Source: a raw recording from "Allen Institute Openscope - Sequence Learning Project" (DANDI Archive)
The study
Head-fixed mice on a running wheel passively watched three 2 s greyscale natural movie clips (A, B, C) while two-photon microscopy imaged four visual cortical areas at two depths each. Sessions in random order came before and after training with the fixed sequence A-B-C. The collection was made to ask whether cortical neurons come to predict a learned sequence, and whether this is common to several areas.

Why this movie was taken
It is one excerpt of many, not chosen for its content, from a training session (repeats 417-427 of 500, 42 min in; three earlier training sessions). Awake female mouse, 167 days old, Cux2-CreERT2;Camk2a-tTA;Ai93; GCaMP6f in upper-layer excitatory neurons brightens when a cell fires. Anteromedial visual cortex (AM), 275 µm deep. Left: fluorescence. Right: the same field as dF/F against each pixel's median in this clip, black 0% to white +28%; flickering speckle is noise. 142 frames over 59.26 s, about 0.42 s apart, each averaging 4 raw frames; smoothed, motion-corrected by the authors; 1.19 µm per pixel. Clips run back to back: A at -1.2 s, B at 0.8, C at 2.8, A at 4.8, and so on. The mouse ran in bouts (up to about 44 cm/s) until about 30 s, then was almost still.

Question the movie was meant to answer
Which cells or processes in this field change in brightness, when, and is there any relation to the clip sequence or to running?

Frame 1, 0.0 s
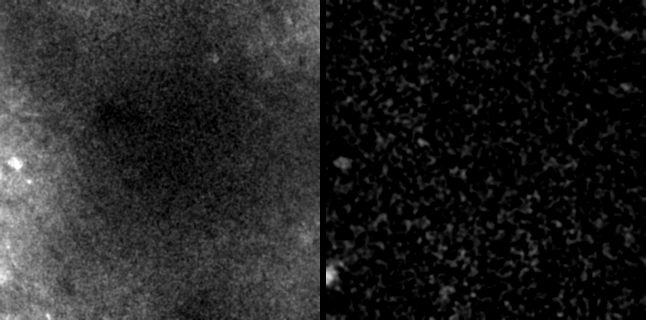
This is a patch of excitatory neurons in the anteromedial visual cortex, at a depth that in mouse is usually lower layer 2/3 or near layer 4. Each neuron gathers visual input, recurrent cortical input and feedback on its dendrites. When it spikes, calcium enters through voltage-gated channels and binds GCaMP6f, which brightens within tens to hundreds of milliseconds and then fades as calcium is pumped out. Single spikes may be lost here, so bursts should dominate. Running, through arousal and neuromodulators, can also shift visual cortical firing. The experiment asks whether repetition of A-B-C, by now highly familiar, leaves neurons responding to a clip or anticipating the next one.

About 1.2 s into clip A, during the period of running bouts, activity is sparse. One source at the lateral margin of the field, cut off by its edge, is clearly above its median, so a cell or bundle of processes there is probably already in a calcium transient. A compact, soma-sized body farther up that margin is bright at baseline but only mildly elevated. Diffuse neuropil glows around both, while the centre is dim, perhaps shadowed by an overlying vessel or weakly labelled, so silence there is hard to judge. One frame cannot link either source to the clip or running.

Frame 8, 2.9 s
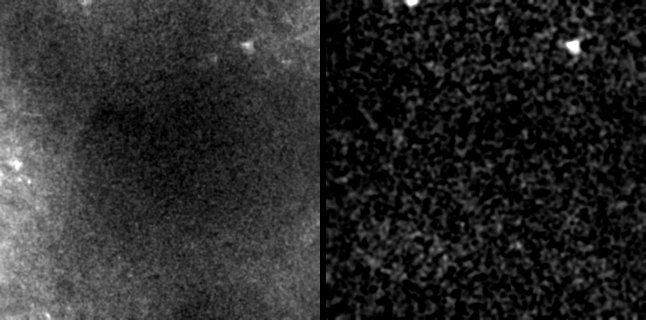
Activity passes from one small set of neurons to another, as expected when sparse excitatory cells fire brief, largely separate bursts. The lateral-margin source from the first note dims slightly, brightens again by 1.3 s and is mostly down by 2.5 s, so its neuron probably spiked again, since one GCaMP6f transient would usually fade sooner. At about 0.8 s, as B replaces A, a second source higher on that margin flashes along with thread-like processes, perhaps dendrites of a neuron cut by the edge, and has largely faded by 1.3 s. The end of A, B's first images or running could each explain one such flash.

A cell cut by another edge of the field switches on between 1.7 and 2.1 s, midway through clip B, and remains bright into C. By 2.9 s a compact, soma-sized neuron brightens abruptly. This is so near C's onset that late-B drive, anticipation, an early C response or running could explain it; repeats must decide. Diffuse signal also rises slightly, from neuropil activity or tissue movement.

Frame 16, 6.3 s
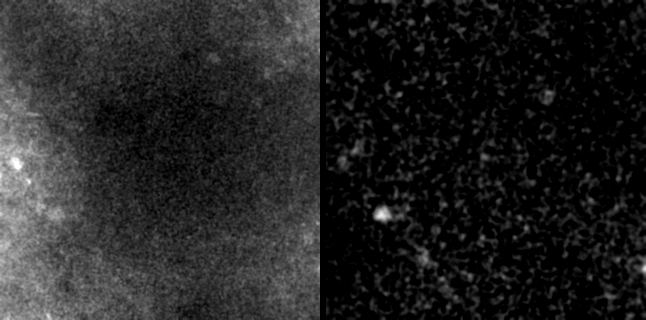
Excitatory neurons keep taking turns in brief bursts, and the first A-B-C cycle now gives way to the next. The compact neuron that fired near C's onset dims by 3.4 s and is gone by 4.2 s. As it fades, a soma beside the brighter lateral tissue switches on by 3.4 s, 0.6 s into C, and decays through 4.2 s; C's images had time to drive it. Another soma is weakly active from 4.2 to 5.0 s.

Around the C-to-A switch at 4.8 s, several cells brighten. One soma appears at 4.6 s, falls by about half at 5.0 s and climbs again to 5.9-6.3 s. It probably fired again in mid-A before its late-C calcium had cleared, as one decaying transient would not recover. Two others peak at 5.0 s, and one of them, at the field's edge, is already raised at 4.6 s. This could be anticipation, late-C drive, an onset response, running or coincidence.

The lateral-margin source active 1.2 s into the first A shows no clear rise at the matching phase here, arguing against a reliable, fixed response to that part of A, though cortical responses often fail on single repeats.

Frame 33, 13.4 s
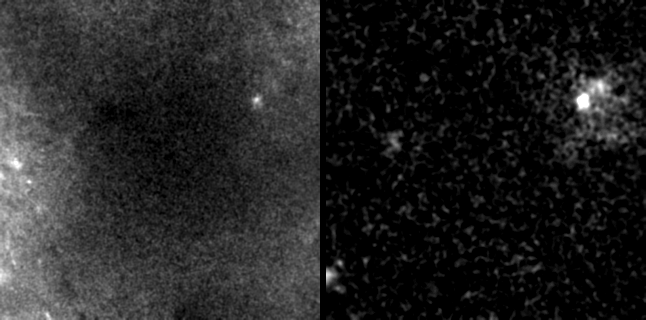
Different neurons keep firing in turn, and some now repeat at similar points of the sequence. At 6.7-7.1 s, as A gives way to B, the margin source that flashed at 0.8 s brightens again, with the mouse nearly still on average. The soma bright in late A has faded by 7.6 s. The soma beside the brighter lateral tissue, active early in the previous C, is on by 8.8 s and stays on until 10.5 s, almost the whole of C, so it probably kept spiking. A second C clip makes it a candidate for C drive, although 8.8 s is too early for a C response. Near the field's far margin, two adjacent cells are bright in turn, one within C at 9.7-10.5 s and the other at 10.9 s, at A's onset, where it also peaked at 5.0 s.

By 13.4 s, 0.6 s into B, a soma at baseline at 12.2 s is the brightest source. Its neighbour and a broad surrounding patch brighten too, perhaps basal dendrites or locally co-active neuropil. The lateral-margin source of the first note is also active, from 13.0 s. None of these was evident at the same phase of B one cycle earlier, which argues against a reliable clip response. The mouse was running, but a global running effect should be less local.

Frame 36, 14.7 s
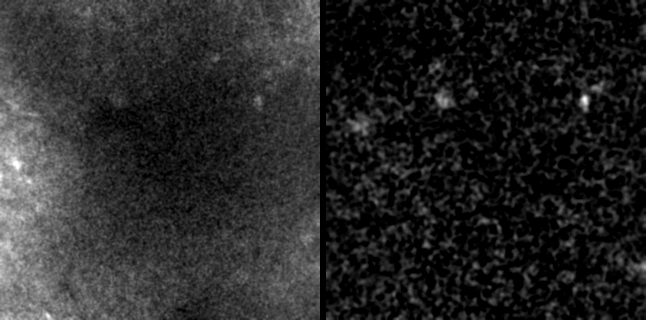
The strongly active neuron is now recovering as calcium is pumped out and GCaMP6f releases its calcium. Its soma brightens slightly further in the raw fluorescence until 13.9 s and then dims through 14.7 s, although its dF/F stays clipped at the display maximum until 14.3 s. This fits one strong burst early in B, with some spikes after 13.4 s, followed by decay. The surrounding patch is largely gone by 14.3 s, probably because its signal was weaker and thin processes clear calcium quickly. Local neuropil or out-of-focus light remain possible. The neighbour fades more gradually, and the lateral-margin source falls over the same second, to near its median by 14.7 s.

At 14.7 s, two other soma-sized patches rise weakly on the lateral side, with another source at the opposite edge. C starts at 14.8 s, too late for its images to be a likely cause. Late B, anticipation, running or spontaneous firing could be, but a single frame this faint needs repeats.

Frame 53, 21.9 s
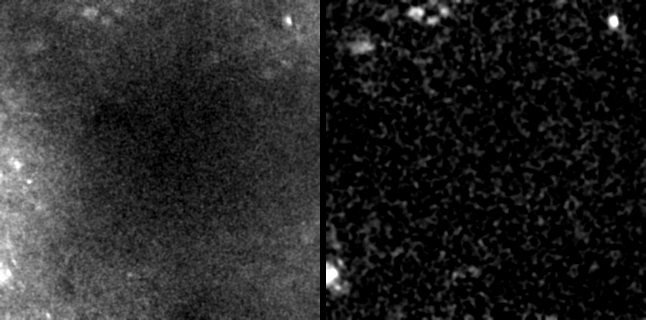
Neurons continue to fire sparsely, but several now do so repeatedly, so their timing can be compared across clips. The soma beside the brighter lateral tissue, active in both earlier C clips, is active again at 15.1 s, 0.3 s into C, and fades by 16.0 s. It is silent in the next C up to 21.9 s. The margin source that flashed at the first two A-to-B switches brightens at 15.1 s, off that phase, but also at 18.9 s, as A again gives way to B. The edge cell that peaked at A's onset twice before rises weakly there again at 16.8 s.

Other cells fit no single moment so well. One compact soma is rising by 18.1 s, bursts late in A and is at its median by 20.6 s, yet is bright again at 21.9 s, 1.1 s into C. A broader patch peaks at 16.4 s, late in C, decays into A and is active again at 21.9 s. A small soma is raised at 16.0 and 21.9 s, both about 1.2 s into C. Its close neighbours and the lateral-margin source of the first note join at 21.9 s, after a nearly quiet field. Shared C drive, a running or arousal change, or local recurrent input could explain this.

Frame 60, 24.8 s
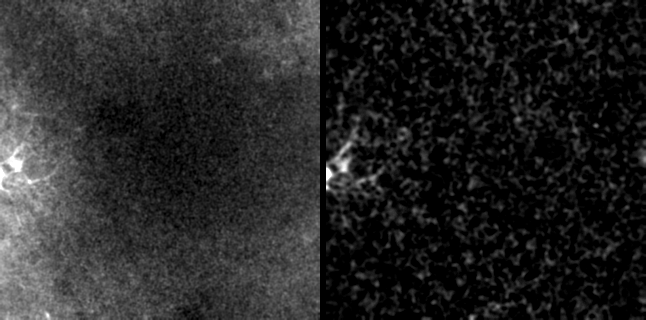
Bursts of different lengths end, and calcium then appears in branching processes at the lateral margin. Of the cells active at 21.9 s, the small ones near the field's edge are almost gone by 22.3-22.7 s, so they probably fired only a few spikes. The lateral-margin source instead stays near its peak until 23.1 s and clears by 24.4 s, while the compact soma dips at 22.3 s, recovers and fades by 24.0 s. Such separate time courses argue against a focus shift and against one drive shared by all.

A baseline-bright soma near the lateral margin switches on by 23.5 s, 0.7 s into A, and decays through 24.4 s with no clear dendritic signal. At 24.8 s, as A gives way to B, the source cut by the margin and branches around this soma brighten abruptly. The same source rose at 0.8, 6.7-7.1 and 18.9 s, four of the five A-to-B switches so far, so a link to this point of the sequence is likely. The mouse was nearly still on average at 24-27 s, so running is not required. The rise falls within one frame (0.4 s) of B's start with nothing in the frame before, so B's first images or the change itself fit, and anticipation would have to be abrupt. Backpropagating spikes or a local dendritic spike are probable.

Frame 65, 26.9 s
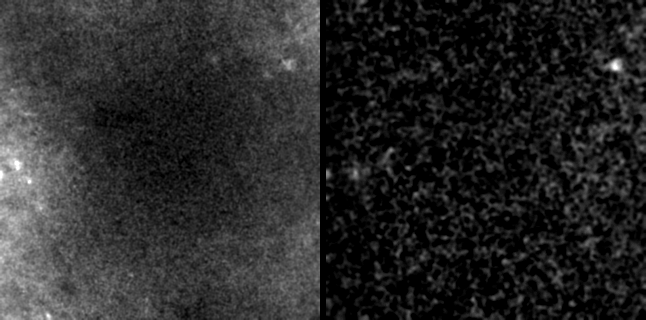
The neurons at the lateral margin clear their calcium, and a different neuron fires across the field. The branching processes lose most of their signal by 25.2 s, while the baseline-bright soma fades over about a second, to its median by 26.1 s. Thin dendrites have more membrane per volume and so extrude calcium faster, although a slight focus shift could add to the loss of the branches. One branch appears to meet this soma, so it may have fired again rather than being ringed only by a neighbour's dendrites. The source cut by the margin decays gradually through B, as a real transient would.

At 26.9 s, a soma near the opposite margin, at baseline at 26.5 s, brightens abruptly. C began only 0.1 s earlier, so late-B drive or anticipation is likelier than a C response, though frame averaging leaves timing uncertain. The field was nearly quiet just before C at 20.6 s. Faint diffuse brightening nearby suggests local neuropil activity or slight movement; with the mouse nearly still on average at 24-27 s, running is a weaker explanation.

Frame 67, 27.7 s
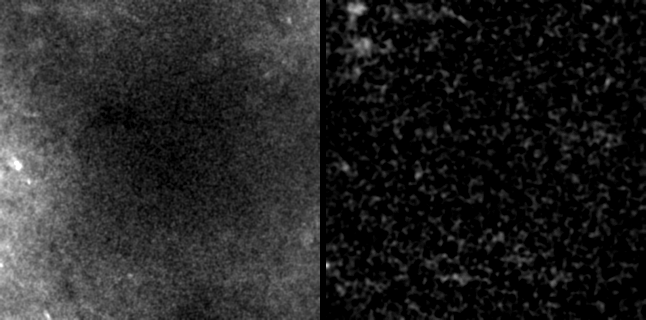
Activity hands over again early in clip C. The soma that fired at 26.9 s has lost about half its signal by 27.3 s and is at its median by 27.7 s. A few spikes followed by GCaMP6f decay could produce this fall, although it is brief beside the second-long recoveries seen earlier.

The edge cell that peaked near A's onset in three earlier cycles, at baseline at 26.9 s, is bright by 27.3 s, 0.5 s into C, so it is not tied to A's onset alone. That leaves enough time for C's first images to reach AM and drive spikes, but late-B drive, resumed running or spontaneous firing would fit too. By 27.7 s it is dimming while the broader, weaker patch just below it rises. That patch was also active within the last two C clips (16.4 and 21.9 s), which favours some C drive, though at varying moments.

Also by 27.7 s, a source cut by the lateral margin disappears from the raw fluorescence and the adjacent bright soma looks different in shape. The tissue or focus probably shifted, so the last dimming may be partly movement.

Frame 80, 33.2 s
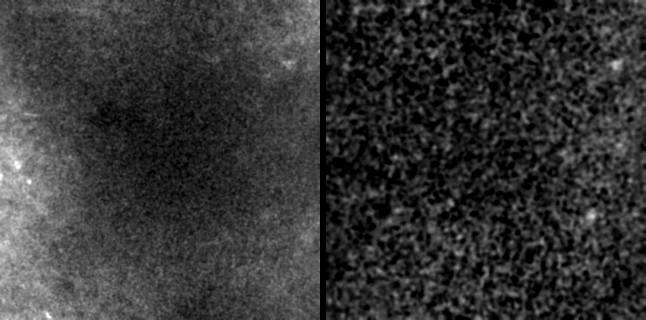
One neuron cut by the field's edge, away from the lateral margin, appears to fire two strong bursts, late in C (28.6 s) and late in A (30.3 s). It is near its median between them, so one decaying transient cannot explain both; if this is spiking, no single clip moment does either. Running could instead have moved a bright cell in and out of the imaged area, which its near-complete disappearance within 0.8 s makes plausible. The edge cell of 27.3 s rises again from 28.6 s to a peak at 29.0 s, at A's onset as in three earlier cycles. A compact soma inside the field is also strongly active at 30.3 s and at its median by 31.5 s.

At 30.7 s, as A gives way to B and running has stopped, the margin source and its branches flash again, its fifth of six such switches, which strengthens the clip link. The field is then nearly quiet through B. At 33.2 s, 0.4 s into C, diffuse signal rises over the whole field by about 4% within one frame, with two small sources. C-driven neuropil activity is possible, as is a brief focus change; so abrupt a rise, three seconds after running ended, does not fit slow vascular recovery.

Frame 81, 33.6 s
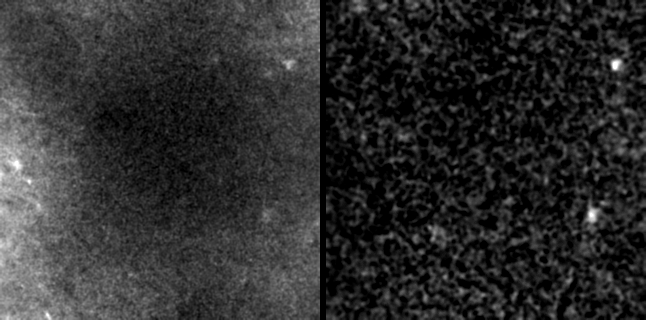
Two neurons away from the lateral margin are now firing together. Both soma-sized sources, faint at 33.2 s, are clearly brighter at 33.6 s, 0.8 s into C. GCaMP6f rises faster than the gap between these frames, so both cells probably kept or resumed spiking within C. The upper one is visible at baseline in the raw fluorescence and is the neuron that fired at C's onset one cycle earlier (26.9 s); the lower emerges there only now.

The diffuse signal around them weakens as they brighten, so these are local events rather than a field-wide brightness change. A brief neuropil rise or focus change fits that diffuse signal.

The mouse is nearly still, so running is an unlikely driver. C's first images have had time to reach AM, and shared visual drive is plausible. Activity begun in late B, local recurrent input or coincidence would also fit, and slight refocusing could exaggerate the upper cell. The next C onset, at 38.8 s, offers a test without running.

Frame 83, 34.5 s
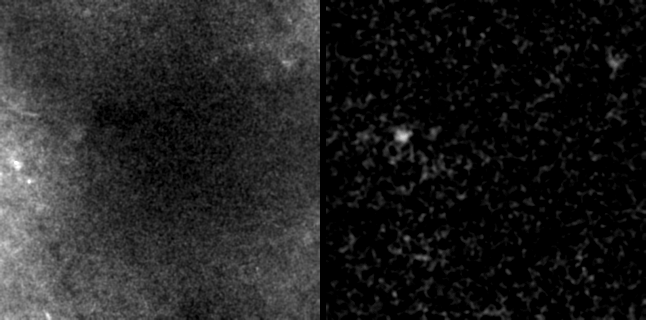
The pair of neurons active early in C falls quiet, and a neuron with a history in C fires late in the clip. By 34.0 s the lower soma is near its median, while the upper keeps a weak residue. Such a fast fall fits a few spikes followed by GCaMP6f decay, more than continued firing through C. A faint patch beneath the upper cell at 34.0 s is too brief and weak to interpret.

At 34.5 s, 1.7 s into C, the soma beside the brighter lateral tissue is clearly active, after a weak rise from 33.6 s. It fired in the first three C clips, missed the next two and has shown no comparable rise in any A or B, so a preference for C is now likely. Its timing varies from C's onset to its end, which suggests unreliable drive rather than one fixed image. The mouse is still, so it does not need running. Weaker signal around it may be local neuropil.

No cell is strongly active at 34.0 s, 1.2 s into C, which weakens the small soma I proposed as C-locked at 16.0 and 21.9 s, although running has since stopped. Thin processes at the lateral margin change in the raw fluorescence, so a slight focus shift may exaggerate the pair's fall.

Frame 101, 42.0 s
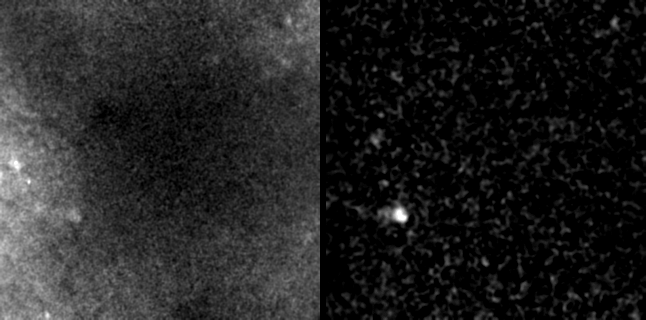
Sparse firing continues with the mouse almost still, and three structures recur at their own clip phases. A close neighbour of the C-active soma fires at 34.9 s, as C gives way to A. After a nearly quiet A, the source cut by the lateral margin and its branches brighten strongly at 37.0 s, 0.2 s into B, as at 24.8 and 30.7 s. It has now risen at six of seven A-to-B switches, with and without running, so chance or locomotion is unlikely. B's first images, the change of clip or an abrupt late-A signal would all fit.

A soma away from this cluster fires by 38.2 s, late in B. At 39.5 s, 0.7 s into C, the pair from 33.6 s does not clearly return, which weakens shared C drive for them. The C-active soma rises from about 39.9 s to 40.8 s, its fifth C clip of seven. As C gives way to A, an edge cell starts at 40.8 s and peaks at 41.2 s, as it did near five of seven A onsets; it also began before A at 4.6 and 28.6 s, so late-C drive or anticipation of A is possible. The neighbour follows at 41.6 s, repeating its order at 34.9 s. By 42.0 s, mid-A, another soma bursts strongly.

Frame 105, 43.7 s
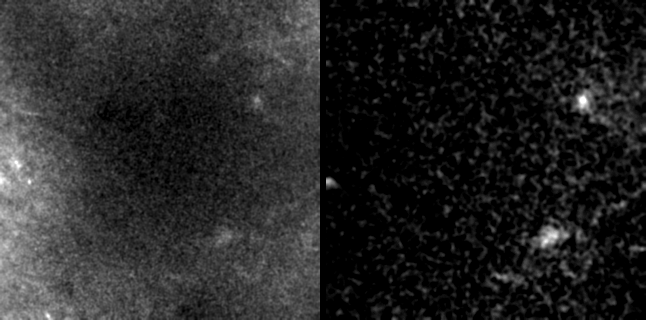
After one strong burst ends, the network is nearly silent across the A-to-B switch, and then separate neurons become active together within B. The soma firing at 42.0 s dims at 42.4 s, keeps only a trace at 42.9 s and is at its median by 43.3 s, as expected when spiking stops and calcium is pumped out. At this switch the lateral-margin source rises only faintly, at 42.9 s, and its branches do not flash, so its response varies in strength.

At 43.7 s, 0.9 s into B, a compact soma brightens abruptly, the one that burst 0.6 s into B at 13.4 s. So does a broader patch, probably a slightly out-of-focus soma with nearby dendrites. Both emerge in the raw fluorescence, and another spot at the lateral margin also rises. B's images could have driven them, but the compact soma did not fire strongly in the four B clips between, so any drive is unreliable. Running is unlikely. Diffuse brightening away from the lateral margin and a thread-like process newly visible near it suggest that slight refocusing may contribute.

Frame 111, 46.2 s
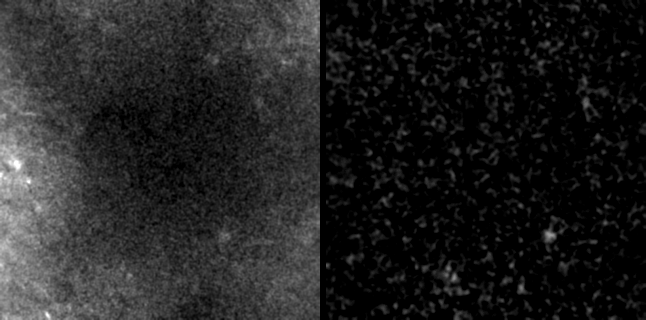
Two neurons finish strong bursts together in clip B and then clear their calcium through C. Both keep brightening after 43.7 s and stand out in the raw fluorescence at 44.1 s, 1.3 s into B, so they probably went on spiking while B played. A smaller source touching the compact soma joins at 44.1 s and fades by 45.0 s; it could be a neighbour or a proximal dendrite. The diffuse signal around them also fades early, whereas both somata decline over about 1.5 s, leaving only traces at 46.2 s. That gradual, parallel decay fits GCaMP6f recovery after a burst and makes the refocusing I suggested at 43.7 s a weaker explanation.

Neither soma rebrightens after C begins at 44.8 s, so C did not visibly re-excite them. Shared B drive or recurrent input is plausible, but one joint event cannot exclude coincidence. Only a faint patch appears elsewhere at 45.8-46.2 s, which gives little support to reliable firing about 1.2 s into C.

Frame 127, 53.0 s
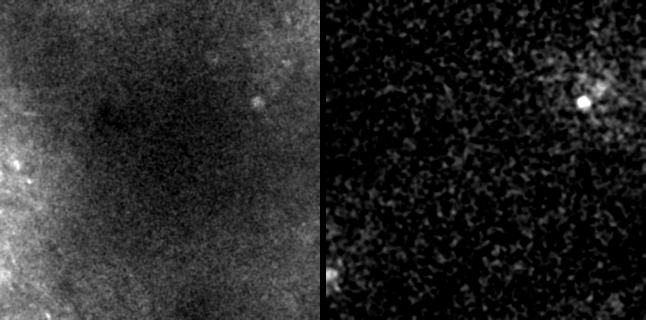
One neuron away from the lateral margin fires two bursts, one in A and one in the following B. It is the upper cell that was active near C's onset at 26.9 and 33.6 s. Its soma is bright by 47.5 s, 0.7 s into A, peaks at 47.9 s, falls to about a third by 48.8 s and rises again to a second peak at 49.6 s, 0.8 s into B, in both raw fluorescence and dF/F. One decaying transient cannot recover, so it spiked again. Only a trace remains at 50.9 s. Firing in A, B and, earlier, C does not suggest tuning to one moment of one clip, and running is unlikely. A separate soma-sized patch active at 47.5 s has nearly faded by 48.3 s. The lateral-margin source rises only faintly at the A-to-B switch, at 48.8 s.

The field is almost silent at 51.7 s, 0.9 s into C, so the cells active in earlier C clips do not return at this phase.

By 53.0 s, 0.2 s into A, the compact soma that burst early in B at 13.4 and 43.7 s fires strongly, again with its fainter neighbour and surrounding neuropil, so it is not specific to B. The lateral-margin source of the first note joins, as at 13.4 s. Late-C drive, spontaneous firing or local recurrent input fits better than A's images.

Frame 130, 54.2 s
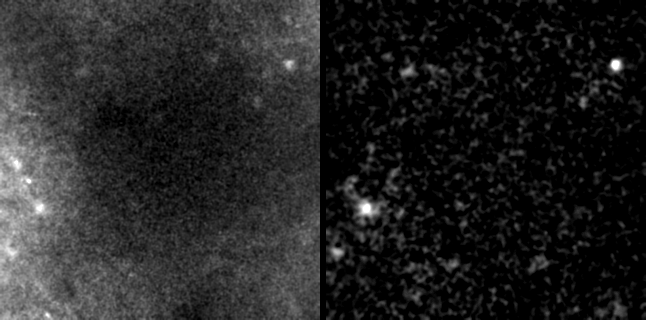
Firing passes from the neuron active at A's onset to two others deeper into the clip. The first soma declines steadily from 53.0 s to a trace at 54.2 s, as expected when a burst ends and GCaMP6f recovers. The neuropil around it is mostly gone by 53.4 s, and the source cut by the lateral margin fades more slowly, to near its median by 54.2 s.

The upper soma of the previous A is weakly raised at 53.8 s and much brighter at 54.2 s, so it probably kept firing or added spikes. Near the lateral margin, a soma at baseline at 53.8 s is strongly active at 54.2 s, with weaker signal in processes around it, perhaps its dendrites. Its sudden emergence in the raw fluorescence leaves a small focus contribution possible, but the distant soma's staged rise is harder to explain that way.

At 1.4 s into A, its images could have driven both cells, and running is unlikely. The upper soma was also active at this phase of the previous A (47.9-48.3 s), but not in the eight A clips before, and it has fired in B and C too. This argues against reliable drive by A; local recurrent input or coincidence remains possible.

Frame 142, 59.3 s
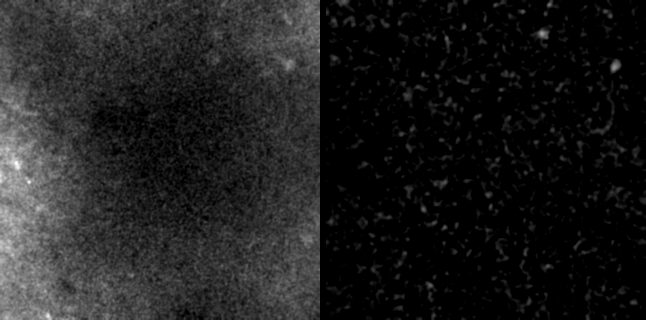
Firing stops in several neurons as clip A gives way to B, and different neurons take over around the start of C. The lateral soma and the distant one are both near their medians by 55.1 s. A few spikes followed by GCaMP6f decay could explain this, but their joint fall, with uneven diffuse signal across the field, leaves a focus shift possible. The margin source does not clearly rise at this A-to-B switch, and the field is silent 1.1 s into B.

From 56.3 s, before C, a soma near the field's edge fires, too early for C's images. Within C, the soma beside the brighter lateral tissue is active from 57.2 to 58.8 s and at its median by 59.3 s, its sixth C clip of ten. An edge soma joins at 58.0 s, 1.2 s into C, where it was also active at 21.9 s. The distant soma is active from 57.2 s, peaks at 58.8 s and is fading 0.5 s into A, while another cell is weakly active.

The first of these is best explained by unreliable drive from C, without running. Most firing this minute is sparse and shifting, but this soma and the margin source repeat in step with the sequence. That shows a clip relation, not a learned one, and anticipation is neither shown nor excluded.

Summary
Excitatory neurons in this patch of AM combine visual, recurrent and feedback input. When they spike, calcium enters and GCaMP6f brightens, then fades as calcium is pumped out. Throughout the movie, a few cells fire at a time while most stay near their medians. A compact soma bursts with its neighbour and surrounding neuropil at 13.4 s, again near 44.1 s and at 53.0 s. Several cells brighten together at 21.9 s. An upper soma fires at 26.9, 33.6, 47.9, 49.6, 54.2 and 58.8 s. Against this shifting background, three structures keep time with the sequence. A source cut by the lateral margin, often with branching processes, brightens as A gives way to B. A soma beside the brighter lateral tissue fires within C. An edge cell often peaks as C gives way to A. Quiet intervals separate events, as at 20.6 and 51.7 s. Some fast, shared changes may include focus shifts.

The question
The movie answers this in part. Scattered somata, sources cut by the margins, some branches and weak neuropil change. Most events follow no clip phase: the compact soma burst twice early in B but once at A's onset, and the upper soma fired in A, B and C. Clip locking is nevertheless present. The margin source rose clearly at six of ten A-to-B switches (0.8, 6.7-7.1, 18.9, 24.8, 30.7 and 37.0 s) and faintly at two more, more than expected by chance even allowing for 43 sources tested (p about 0.003). The lateral soma was active in six of ten C clips (3.4, 8.8-10.5, 15.1, 34.5, 40.8 and 57.2-58.8 s), with no comparable burst in A or B (corrected p about 0.05). The edge cell peaked near five of ten A onsets (corrected p about 0.01 for a short window), but also within C. Each fails on some repeats. Anticipation is not shown, because a 0.4 s frame cannot separate the end of one clip from the start of the next.

Running is not required: the margin source and lateral soma were active both in running bouts and when the mouse was still. Somewhat more transients began in the running bins, but the bouts are few and movement can mimic them. In other AM recordings, running often goes with lower activity during visual stimuli (PMC8967903).

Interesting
First, the margin source and branches flash at A-to-B switches, but not regularly at the other switches. They could be driven by B's first images, by the change from A to B, or by a learned expectation. In an excerpt of this same field with clips in random order nine days earlier, the source showed no consistent rise at B onsets, but only two A-to-B switches occurred. I am confident of the locking, less of its cause. Faster imaging over all 500 repeats, with a swapped or omitted B, would separate these.

Second, the lateral soma prefers C but fires anywhere from its onset to its end, and skips four repeats. It showed no clear C response in that random-order excerpt or in an early training excerpt of the field. Learning, drift of responses across days or a slight change of plane could explain this. In V1, responses to repeated movie clips come as sparse episodes whose gain changes across weeks (PMC8397750). Confidence in a C preference is moderate. All repeats from every session, with the cell matched by a structural stack, would test it.

Third, the compact soma has a fainter close neighbour that joins it in all three bursts (13.4, 44.1 and 53.0 s), at different clip phases. They could be connected or share input, or the neighbour could be its dendrite. The recurrence is fairly certain, the cause is not. A structural stack and correlations across the session would help.

